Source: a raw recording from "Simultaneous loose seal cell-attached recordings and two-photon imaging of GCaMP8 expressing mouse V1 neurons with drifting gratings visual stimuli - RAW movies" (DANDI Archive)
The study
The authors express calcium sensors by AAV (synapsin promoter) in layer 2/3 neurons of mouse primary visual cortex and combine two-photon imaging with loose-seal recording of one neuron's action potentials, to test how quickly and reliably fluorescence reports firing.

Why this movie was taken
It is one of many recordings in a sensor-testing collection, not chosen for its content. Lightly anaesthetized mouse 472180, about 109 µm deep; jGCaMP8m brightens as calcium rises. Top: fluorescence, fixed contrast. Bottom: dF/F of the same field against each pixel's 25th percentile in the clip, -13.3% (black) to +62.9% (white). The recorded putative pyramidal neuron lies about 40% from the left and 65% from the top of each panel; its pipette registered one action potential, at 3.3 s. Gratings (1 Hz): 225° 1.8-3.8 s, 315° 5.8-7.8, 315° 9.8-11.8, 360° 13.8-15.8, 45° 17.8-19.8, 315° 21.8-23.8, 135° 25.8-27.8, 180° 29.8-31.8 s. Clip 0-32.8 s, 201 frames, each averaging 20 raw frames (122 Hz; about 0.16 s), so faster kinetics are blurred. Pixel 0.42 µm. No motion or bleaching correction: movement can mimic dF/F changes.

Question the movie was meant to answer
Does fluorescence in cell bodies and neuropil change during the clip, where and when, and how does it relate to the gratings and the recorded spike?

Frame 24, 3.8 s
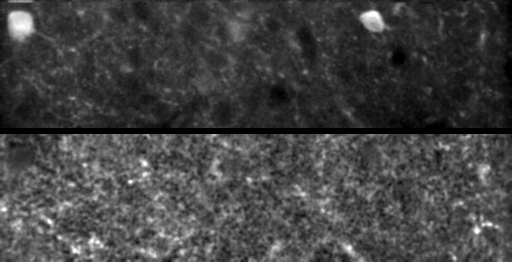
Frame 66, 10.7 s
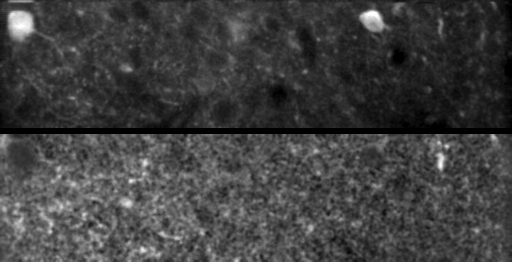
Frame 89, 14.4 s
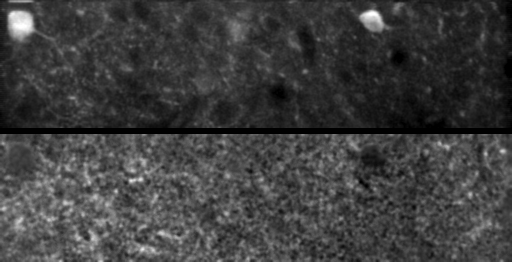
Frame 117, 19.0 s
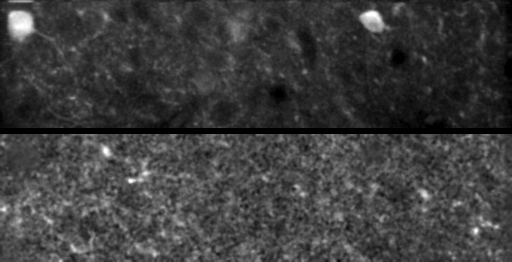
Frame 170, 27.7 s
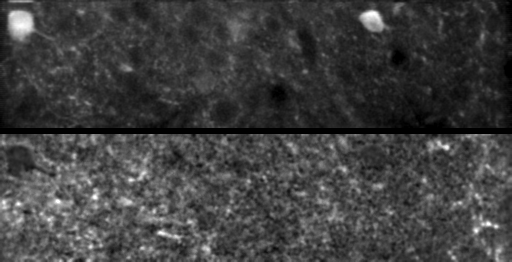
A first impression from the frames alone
A neurite lights in all four gratings of one orientation (three 315°, one 135°) and in none of the sampled frames of the other four. Seen: the same small process is bright at 7.4, 11.2, 12.1, 22.5, 23.3, 26.2, 27.1 and 27.7 s, all during or just after 315° or 135°. I cannot find it clearly at 2.8-3.8 (225°), 14.4-15.9 (360°), 18.7-19.7 (45°) or 30.8-31.8 s (180°). It is also absent at 6.6 and 10.2 s, so it seems to join late in some 315° trials. Known: 315° and 135° gratings share one orientation, and layer 2/3 axons and dendrites can be orientation selective. Inference: this is an orientation-selective axon or dendritic branch inside a broadly driven neuropil. The notes judged that tuning could not be read because directions mostly appear once, but orientation is repeated four times here.

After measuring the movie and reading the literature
Nerve process favours one orientation but answers others
A tiny nerve process in mouse visual cortex brightened most in the four trials with stripes of one orientation, but it also clearly brightened in three of the four other trials, so it is broadly tuned rather than exclusive.

Two tests the claim needs could not be run: no other movie of this cell is offered, and no 90° or 270° grating was shown. Within the clip, the strong claim fails. The small process near the top right brightens above control in four of four trials at 135°/315° and also in three of four others: 225°, 360° and 45°. The remaining 180° response (9.9%) is within what random pairs of the same shape give (7.3% do as well), so neuropil may explain it.

The process is real. It appears as two sharp puncta about 3 µm apart, with a dimmer third. They can be seen by eye in frames of the 225°, 360° and 45° trials that the first reader did not see or could not make out. Movement is under a third of a pixel and unrelated to the signal. Frame averaging blurs timing but cannot create trial-specific brightening; sparse frames and bright surroundings can create the apparent blanks.

A weaker form survives. Neuropil-corrected responses are 32-38% at 315° and 135°, 27% at 360°, 23% at 225° and 16% at 45°. The axis mean is 34.3, the orthogonal mean 19.5, an index of 0.27. The same ordering held in 26 of 27 position and coefficient choices and 8 of 9 radius and window choices. It breaks without neuropil correction, or without subtracting each trial's own baseline, and 13 of 300 control pairs show it too. Since the site was chosen after looking, this is weak evidence of tuning. The late joining is an ordinary slow rise, shared by 360° and 45°.

Across the field, small sites follow orientation labels (exact p 2/420, also when spaced), but among spaced sites the 135° axis does not stand out: 5 of 63, tied with its complement. Of five other movies, one clearly shows label-following, one is mixed and three are not significant. A positive control at (78,53) shows that near-absence at three gratings can be measured.

The likeliest account is a broadly tuned axon or dendrite segment, at about 70%; chance gain differences are the main rival. Which kind of process it is, and whether sources are mixed, is untested. The nearest paper opened is PMC8918919, on tuned thalamic boutons in mouse V1; PMC5519560 covers grating-driven neuropil. The source paper, in the passages read, covers cell-body tuning and neuropil as contamination. Little is left as new, and the finding scores low.

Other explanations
1. Exclusive orientation selectivity (first reader): contradicted by 3 of 4 other trials (225°, 360°, 45°).
2. Untuned neurite whose trial-to-trial gain happened to favour four trials, found by looking: about 22%. For: post-hoc choice, single repeats, 4.3% of control pairs show the ordering, 360° close to 315°. Against: three 315° repeats and 135° agree (31.6-37.6) and orthogonal responses are about 57% of them.
3. Two overlapping sources, one tuned and one broad or direction-biased (360° 27.2 vs 180° 9.9): about 25%, compatible with either account. The fainter punctum at 432 differs (225° 13.7, first 315° 5.6), noisily.
4. Motion or neuropil bleed-through as the whole signal: under 3%. Motion below 0.3 px and uncorrelated; ring dF/F is 5-10% and not largest on the 135° axis; same-geometry controls far smaller. Bleed-through could account for the small 180° response.
5. First reader's blanks as sparse sampling and low contrast against bright neuropil: supported.

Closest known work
Nearest: PMC8918919 (opened in passages), orientation tuning of LGN and LPN axon boutons in mouse V1, using bouton ROIs and ring subtraction; orientation-selective LGN boutons were 41.3% in layer 1 and 35.6% in layer 2/3, so many are not selective. Same: small puncta, drifting gratings, graded tuning. Differs: identified thalamic axons, 12 directions, repeats. Nothing of substance is left as new here beyond one example with a different sensor.
PMC5519560 (opened in passages): V1 layer 2/3 neuropil patches respond reliably to gratings under light anaesthesia and carry direction information; patches, not single neurites.
PMC6879601 (opened in passages): somatic orientation tuning after removing dendrites; different readout.
PMC5792425 (opened in passages): structural dynamics of L2/3 boutons; not tuning.
PMC8572142 (not opened, abstract only): functionally typed thalamic axons in V1.

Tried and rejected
Could not be run: the same neurite in other movies of this cell (none offered); raw 122 Hz frames; 90° and 270°.
Rejected: exclusive tuning; motion; late joining specific to 315°; my own first statement that all eight gratings drive it, narrowed to seven by the random-pair control; my statement that the 135° axis dominates small sites, which does not survive spacing them.
Positive control: (78,53) gives 7.2, 17.7, 20.0, -1.1, 1.6, 25.5, 21.3, -0.8 (index 0.66), so the measurement can show near-absence; it was picked as best separated of 154 and is not conspicuous in trial maps.
Processing: each frame averages 20 raw frames with smoothing, which blurs timing and could merge adjacent fibres but cannot create trial-specific brightening at fixed puncta. The dF/F panel's per-clip percentile baseline and fixed contrast, with a sparse excerpt of frames, can produce the apparent absences. The fluorescence panel and the dF/F panel agree. A single optical plane, no projection, so out-of-plane mixing remains possible.
A first script failed on array indexing; seven searches found nothing on this neurite.

